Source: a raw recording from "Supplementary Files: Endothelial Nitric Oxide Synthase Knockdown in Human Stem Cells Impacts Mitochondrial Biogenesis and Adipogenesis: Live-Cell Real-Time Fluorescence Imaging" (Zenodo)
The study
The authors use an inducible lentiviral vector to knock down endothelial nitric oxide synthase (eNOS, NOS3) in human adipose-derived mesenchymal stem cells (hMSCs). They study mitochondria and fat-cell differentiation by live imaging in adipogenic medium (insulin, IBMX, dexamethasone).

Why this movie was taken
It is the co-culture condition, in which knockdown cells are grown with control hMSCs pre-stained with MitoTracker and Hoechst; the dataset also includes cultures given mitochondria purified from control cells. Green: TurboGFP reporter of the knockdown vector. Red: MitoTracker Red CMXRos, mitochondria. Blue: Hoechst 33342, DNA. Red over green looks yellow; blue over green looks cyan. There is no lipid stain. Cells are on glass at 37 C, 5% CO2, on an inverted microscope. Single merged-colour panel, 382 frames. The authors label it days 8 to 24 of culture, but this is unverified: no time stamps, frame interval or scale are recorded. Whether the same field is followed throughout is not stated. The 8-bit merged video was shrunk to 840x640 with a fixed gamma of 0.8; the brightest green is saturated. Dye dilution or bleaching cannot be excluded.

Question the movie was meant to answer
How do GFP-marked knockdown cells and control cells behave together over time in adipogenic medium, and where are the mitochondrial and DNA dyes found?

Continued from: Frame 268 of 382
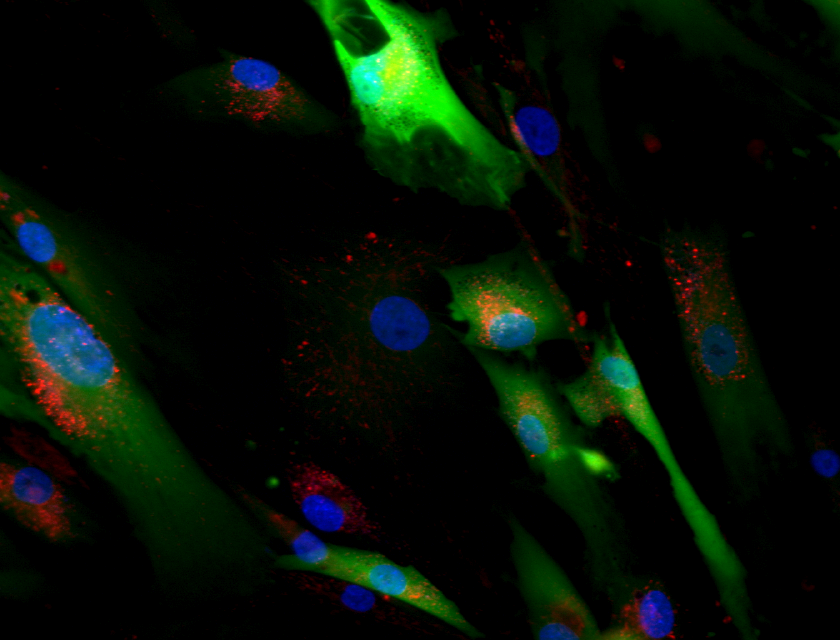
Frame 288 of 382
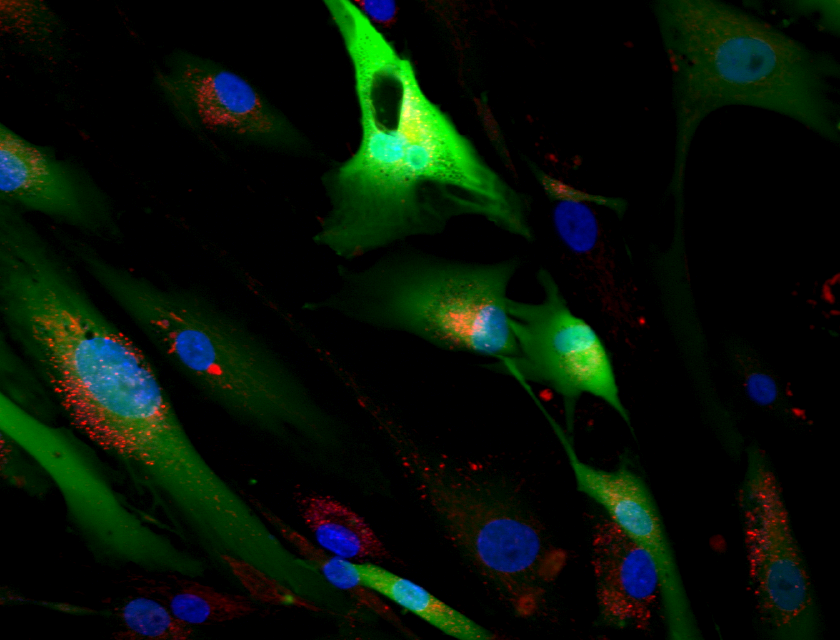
The brightest knockdown cell now shows two adjacent nuclei, so it is probably binucleate. Small round holes persist around them as its front respreads, keeping it the best lipid-droplet candidate. Its rear gap narrows to one dark oval as the strand crossing it disappears, so an opening in stretched cytoplasm fits better than a vacuole.

The TurboGFP ball loses its reporter over one or two frames at the edge of the other knockdown cell, leaving a blurred MitoTracker-labelled remnant, just as the first ball did beside a control cell. A repeat next to a knockdown cell shows that reporter loss is not special to control cells; rupture of an ageing fragment fits, and uptake is unproven. Dim MitoTracker bodies later lie beside the large-nucleus control cell, but their origin is uncertain.

The knockdown cell below, with similar small holes, repolarises once the large-nucleus control cell leaves. It pushes a broad lamella into the freed space, with its MitoTracker-labelled mitochondria between nucleus and front. That control cell trails a long string of MitoTracker puncta, probably retraction fibres; other migrating cells can shed mitochondria in migrasomes.

A thin TurboGFP- and MitoTracker-positive fragment overlaps another control nucleus, then slips to the rear of that cell as it moves on. This favours surface contact over engulfment. The long-tailed knockdown cell compacts as its tail thins and shortens.

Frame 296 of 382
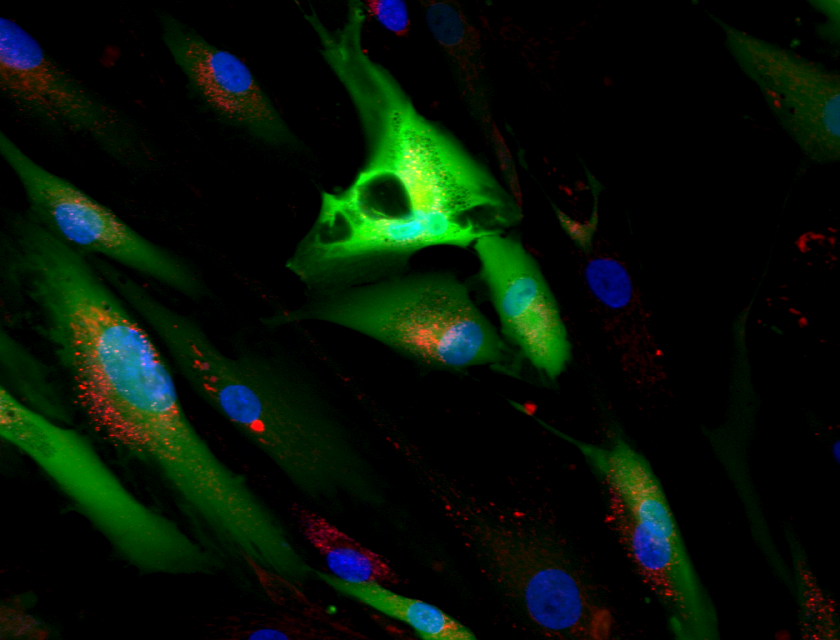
The brightest, binucleate knockdown cell advances as one unit, its rear drawn into a thin, branched tail. Its dark oval rounds up behind a bright rim and travels with the nuclei, which lie flattened against it. The oval is almost as dark as the glass around the cell, and it began as a gap crossed by strands, so an opening rounded by tension fits better than a vacuole, which would usually keep cytoplasm above or below it. Irregular openings crossed by strands form beside the nuclei in the same way, as stretched lamella. Small round holes persist around its MitoTracker-labelled mitochondria, still only droplet candidates.

The star-shaped knockdown cell below extends a broad arm onto this cell, then abruptly detaches and contracts into a smooth spindle. TurboGFP does not visibly move between them.

A control cell slides over or under another knockdown cell until their nuclei overlap, so its MitoTracker puncta appear inside TurboGFP cytoplasm without any transfer.

The thin fragment bends into a V trailing the departing control cell, suggesting surface tethering.

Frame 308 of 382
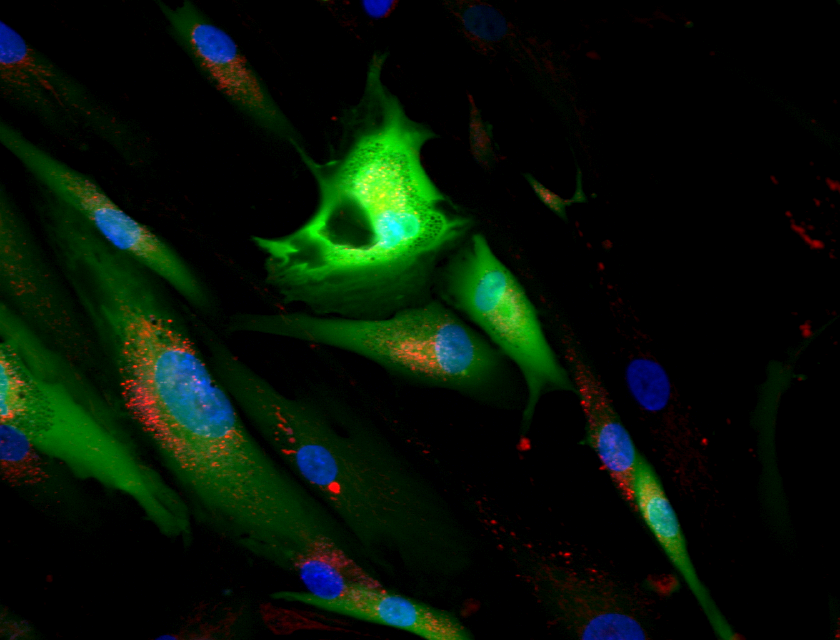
The brightest, binucleate knockdown cell withdraws its thin upper tail while fanning a broad, ruffled lamella toward the knockdown cells below, so it is repolarising, probably through actin-driven protrusion at that edge. Side openings in its lamella fill, split and reopen quickly, as expected of thin, stretched cytoplasm. The large oval persists but becomes angular, pulled between cytoplasmic strands, which again fits an opening under tension. Small round holes remain dense around its MitoTracker signal and toward the edge, and are still the better droplet candidates.

The overlapping control and knockdown cells slide apart into a line. MitoTracker puncta leave with the control nucleus, while the knockdown cell narrows into a spindle, supporting overlap without visible transfer. The V-shaped fragment lets go as its control cell departs, so any tether was temporary.

A rounded, Hoechst-bright cell passes quickly through and leaves; it could be mitotic, dying or loosely attached.

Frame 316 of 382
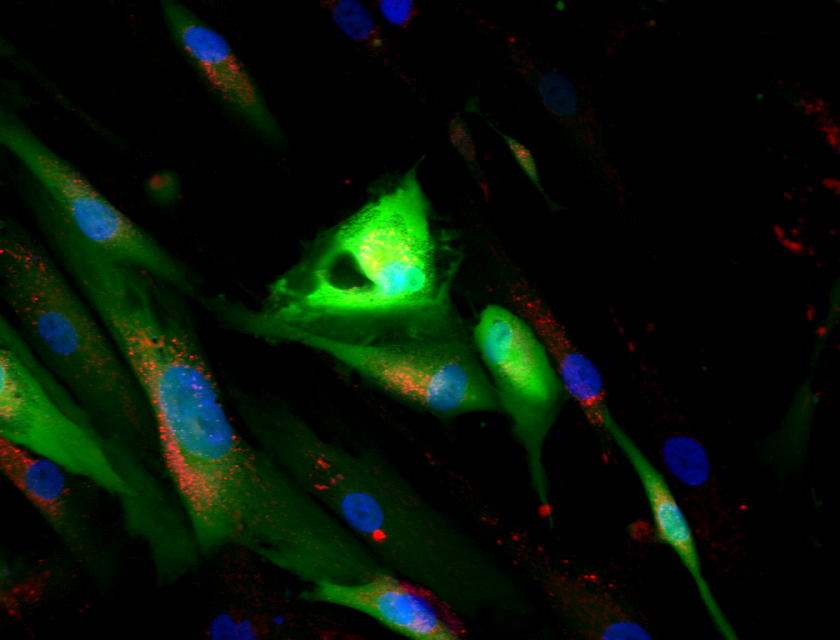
The brightest, binucleate knockdown cell follows its new polarity: it shortens its former upper tail, its nuclei advance together, and its thin lamella reaches or overlaps the knockdown cell below. Its side contacts fail along the way. A knockdown neighbour's process stretches to a thread and breaks. Then the right-hand knockdown spindle abruptly lets go and blunts its end while the facing edge draws back, leaving finger-like retraction fibres. Contact inhibition or tension pulling the junction apart could explain this. The large oval narrows as the cell compacts, fitting a deformable hole, though a squeezed vacuole is not excluded. Small round holes persist.

Below, a control cell slides across a knockdown cell until their nuclei overlap, and its MitoTracker signal emerges at the far side, again crossing without visible transfer. Another control cell moves away from its aligned knockdown spindle, which lengthens a thin process between them, probably still adhering. The large-nucleus knockdown cell narrows, and its MitoTracker gathers along one side and behind or ahead of its nucleus as polarity shifts. The V-shaped fragment straightens into a spindle, consistent with release from tension.

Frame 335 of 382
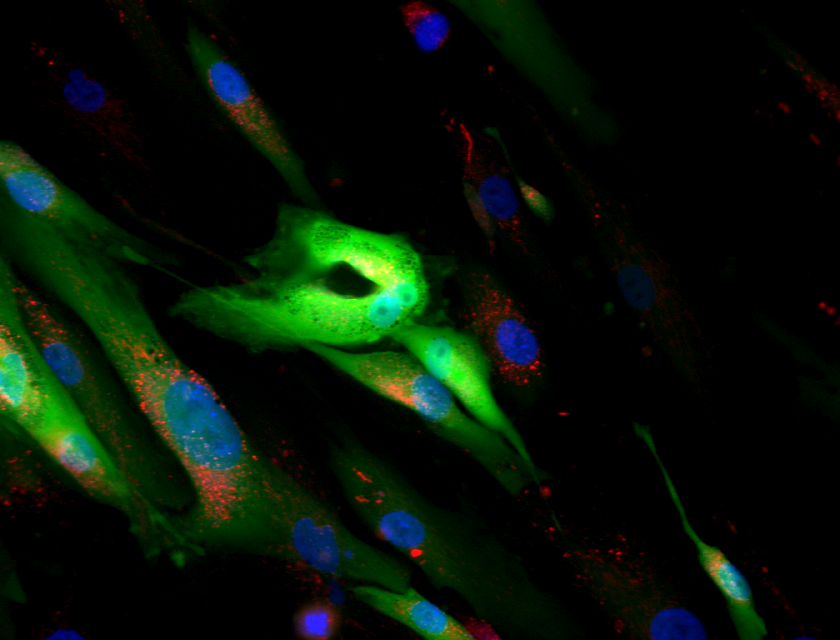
The brightest, binucleate knockdown cell stops advancing on one narrow front and respreads, retracting its upper point and curving like a C around the large angular gap, which fits a cytoplasmic opening better than a vacuole. Small round holes of similar size now line much of its periphery, still the best lipid-droplet candidates, though unproven. The knockdown spindle that let go soon sends ruffled, finger-like protrusions back and rejoins it, so that separation was brief and tension failure explains it at least as well as contact inhibition. The two lower knockdown cells then lie in parallel.

The control cell beside them retreats and rounds, its MitoTracker puncta spreading around the nucleus, while its former partner keeps the released process as a trailing tail. At the left, a control nucleus slides into overlap with a knockdown cell and merely looks TurboGFP-positive. Below, another with a lobed nucleus and small Hoechst bodies, possibly micronuclei, overlaps the large-nucleus knockdown cell. Beside it a rounded cell arrives, with compact Hoechst and a shell of MitoTracker, either arrested in mitosis or dying. A newly arrived control cell meets the TurboGFP fragment, which shortens to a teardrop without visible uptake.

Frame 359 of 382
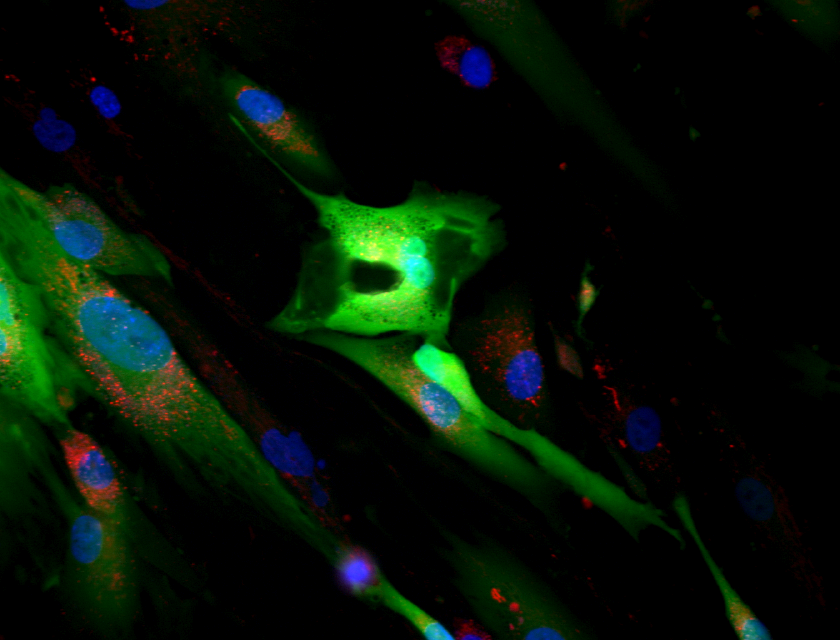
The brightest, binucleate knockdown cell spreads along a new side. It pushes finger-like protrusions and then ruffles toward the nearby control cell, and these broaden into a thin sheet with a bright rim, probably by actin-driven protrusion. The opposite lamella thins too, leaving a square body under tension from several corners, and its paired nuclei rotate together. The dark gap stays angular and darker than the thin sheets, still fitting an opening through the cell. Small round holes persist as droplet candidates.

The adjoining knockdown spindle lengthens greatly; its nucleus stays at the end touching the binucleate cell while the far tip flares toward the long-tailed knockdown cell, perhaps probing for new adhesions.

At the left, a MitoTracker-rich, control-like cell emerges from overlap with a knockdown cell. The control cell with the lobed nucleus also slides clear of the large-nucleus cell, its small Hoechst bodies persisting. Another control cell leaves the TurboGFP teardrop behind. These passages favour overlap and contact over uptake. The rounded cell stays round and undivided throughout, far longer than the few frames of the earlier division, so it is stalled in mitosis or failing rather than dividing normally.

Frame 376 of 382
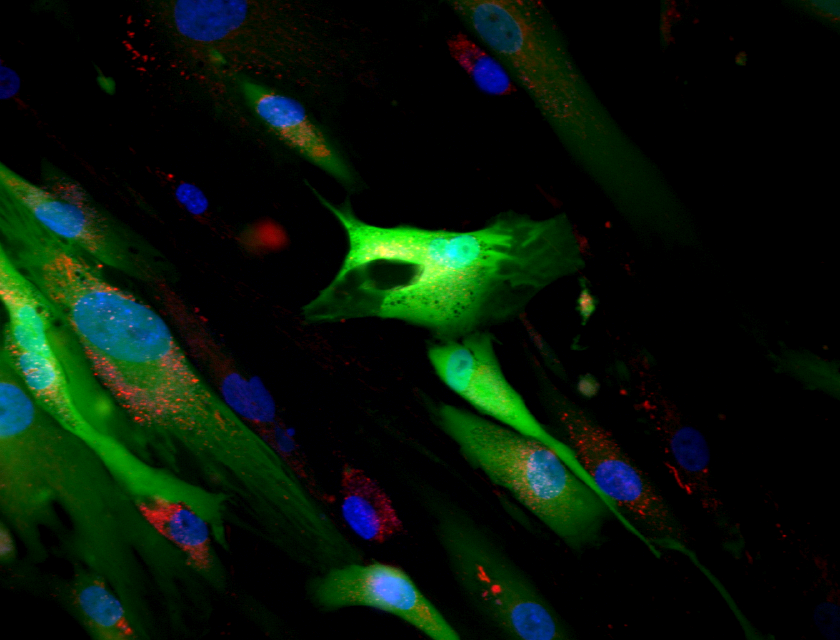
The brightest, binucleate knockdown cell has chosen its new front. The lamella facing the departing control cell first narrows to a stalk with a flared tip, then spreads quickly into a broad, ruffled sheet, and both nuclei shift toward it. Opposite, the thin attachment lets go, so traction probably outcompeted rear adhesion. The dark gap and small round holes persist.

This repolarisation separates its neighbours. The lower knockdown cell's process is drawn out, breaks contact and blunts with fingers. The adjoining spindle thickens beside the binucleate cell while its far process thins to a thread, so its flared tip did not become a stable front.

At the left, the knockdown cell with clustered nuclei sends a long process onto the retreating MitoTracker-rich control-like cell, without visible exchange. The rounded, Hoechst-bright body comes to overlap a knockdown nucleus until the two cannot be separated; it stays blurred, so it probably lies above that cell. Near the teardrop, another fragment rounds into a ball, probably losing adhesion.

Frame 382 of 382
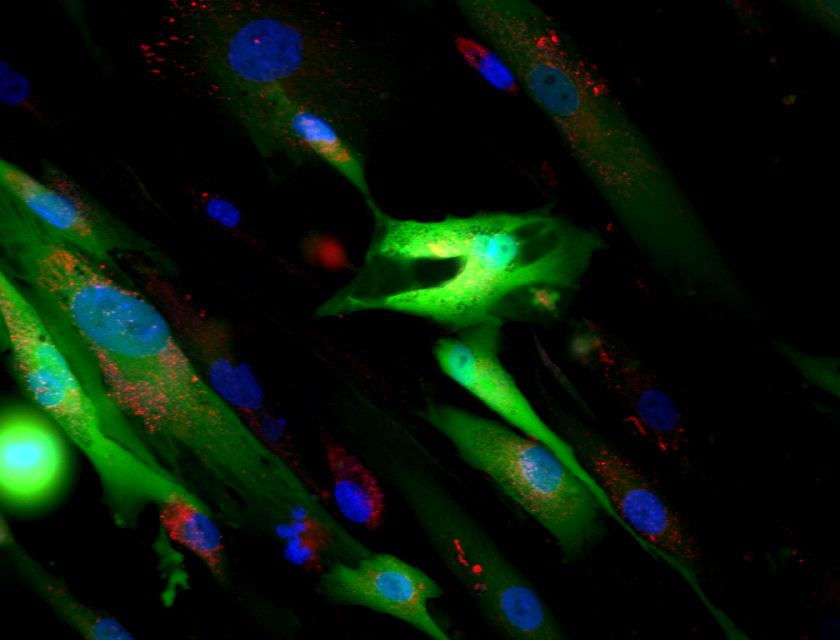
The large, thin knockdown cell at the left suddenly loses its spread attachment: its sheet draws in within one frame and it becomes a ball by the next, its TurboGFP far brighter because the cytoplasm is thicker. A strip left beside the MitoTracker-rich control-like cell shrivels into lumps. Mitotic rounding or detachment before death could explain this; its Hoechst stays one mass, with no division seen.

The long-rounded, Hoechst-bright cell slides back out from over the knockdown nucleus, so it had only overlapped. Within a frame its DNA goes from one round mass to a curved chain of lobes, and this spreads into focus beside MitoTracker signal. The lobes stay joined and end about as bright as the neighbouring interphase nucleus rather than more condensed. Leaving a stalled mitosis without dividing fits at least as well as apoptotic fragmentation. Such slippage makes multinucleate cells in stressed human fibroblasts (PMC4562906) and could explain some multinucleate cells here, though that is a guess.

The binucleate cell's new front thins, opening TurboGFP-poor windows, and overlaps the teardrop fragment, without proven uptake. An upper knockdown spindle forms a thin bridge to it, and the dark gap stretches, fitting tension.

The movie ends with migratory cells, droplet candidates but no clear adipocyte, and both dyes in both populations without demonstrated transfer.

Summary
Knockdown hMSCs (TurboGFP-positive) and control cells stayed mesenchymal and migratory throughout; no clear adipocyte formed. Times are frame numbers, because the stated days 8-24 are unverified. Cells moved by pushing out lamellae, choosing among competing fronts and pulling in or losing tails, presumably through actin protrusion and actomyosin contraction. A binucleate knockdown cell migrated as one unit (61-94); its tail then broke (by 120), leaving a nucleus-free piece. Control cells often passed over or under knockdown cells and emerged apparently unchanged (296-359). MitoTracker faded by more than half over frames 1-31 in both populations, with Hoechst fading less, and its threads became mostly puncta by about frame 83. A control-like cell divided (rounding at 228, two cells by 232), and most of a bright MitoTracker clump went to one daughter's side. From about frame 243, the brightest knockdown cell carried persistent small round holes, the best lipid-droplet candidates; its large angular gap was probably an opening through the cell. At the end a knockdown cell rounded abruptly, and a long-rounded cell's DNA became a chain of lobes, from failed mitosis or apoptosis.

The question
The movie answers partly. It clearly shows behaviour: both populations mix, touch briefly, overlap and separate, sometimes with retraction or respreading (268-335). Dye location is also clear: MitoTracker and Hoechst are in both populations from frame 1 to frame 382, and at frame 1 knockdown cells hold at least as much perinuclear MitoTracker as control cells. The dyes therefore cannot identify control mitochondria. Direct staining, leakage or earlier transfer all remain possible; MitoTracker Red can pass between cells without mitochondria (PMC10917768). No transfer into a knockdown cell's mitochondrial network was seen. The best uptake candidate runs the other way: a knockdown fragment joined a control cell, lost TurboGFP and travelled beside its nucleus (37-148). Fat-cell differentiation is unresolved without a lipid stain, and eNOS effects cannot be isolated without comparison cultures; faint TurboGFP also blurs cell identity.

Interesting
1. Knockdown cells shed nucleus-free, MitoTracker-containing pieces, some of which collapsed into balls; two lost TurboGFP abruptly but kept MitoTracker, one beside a control cell (91) and one beside a knockdown cell (275-277). This could be rupture, or engulfment with acid quenching. Shedding is certain, uptake is not. Test with confocal z-stacks, a pH-stable reporter, LAMP1 and phagocytosis inhibitors.

2. Some knockdown cells had paired, clustered or very large nuclei (61-120, 181, 268-382), suggesting failed division, fusion or senescence-linked polyploidy. One rounded cell stayed undivided for about 50 frames, against about four for the normal division, then showed a lobed nucleus (328-382), as expected of mitotic slippage, though death is possible. A link to eNOS loss is a guess, since one control cell also had a lobed nucleus. Test by counting across scrambled-vector cultures, DNA content, membrane staining, a caspase reporter and lineage tracking.

3. MitoTracker changed from threads to puncta in both populations (1, 83, 195) while it faded, although one control cell still held bright threads late (216-235). Bleaching or dye loss probably explains the early fading; the change of shape could be fragmentation, lysosomal dye or phototoxicity. The change is fairly certain, its cause is not. Test with a genetically encoded mitochondrial marker, LAMP1 co-labelling, a membrane-potential dye and a low-light control.

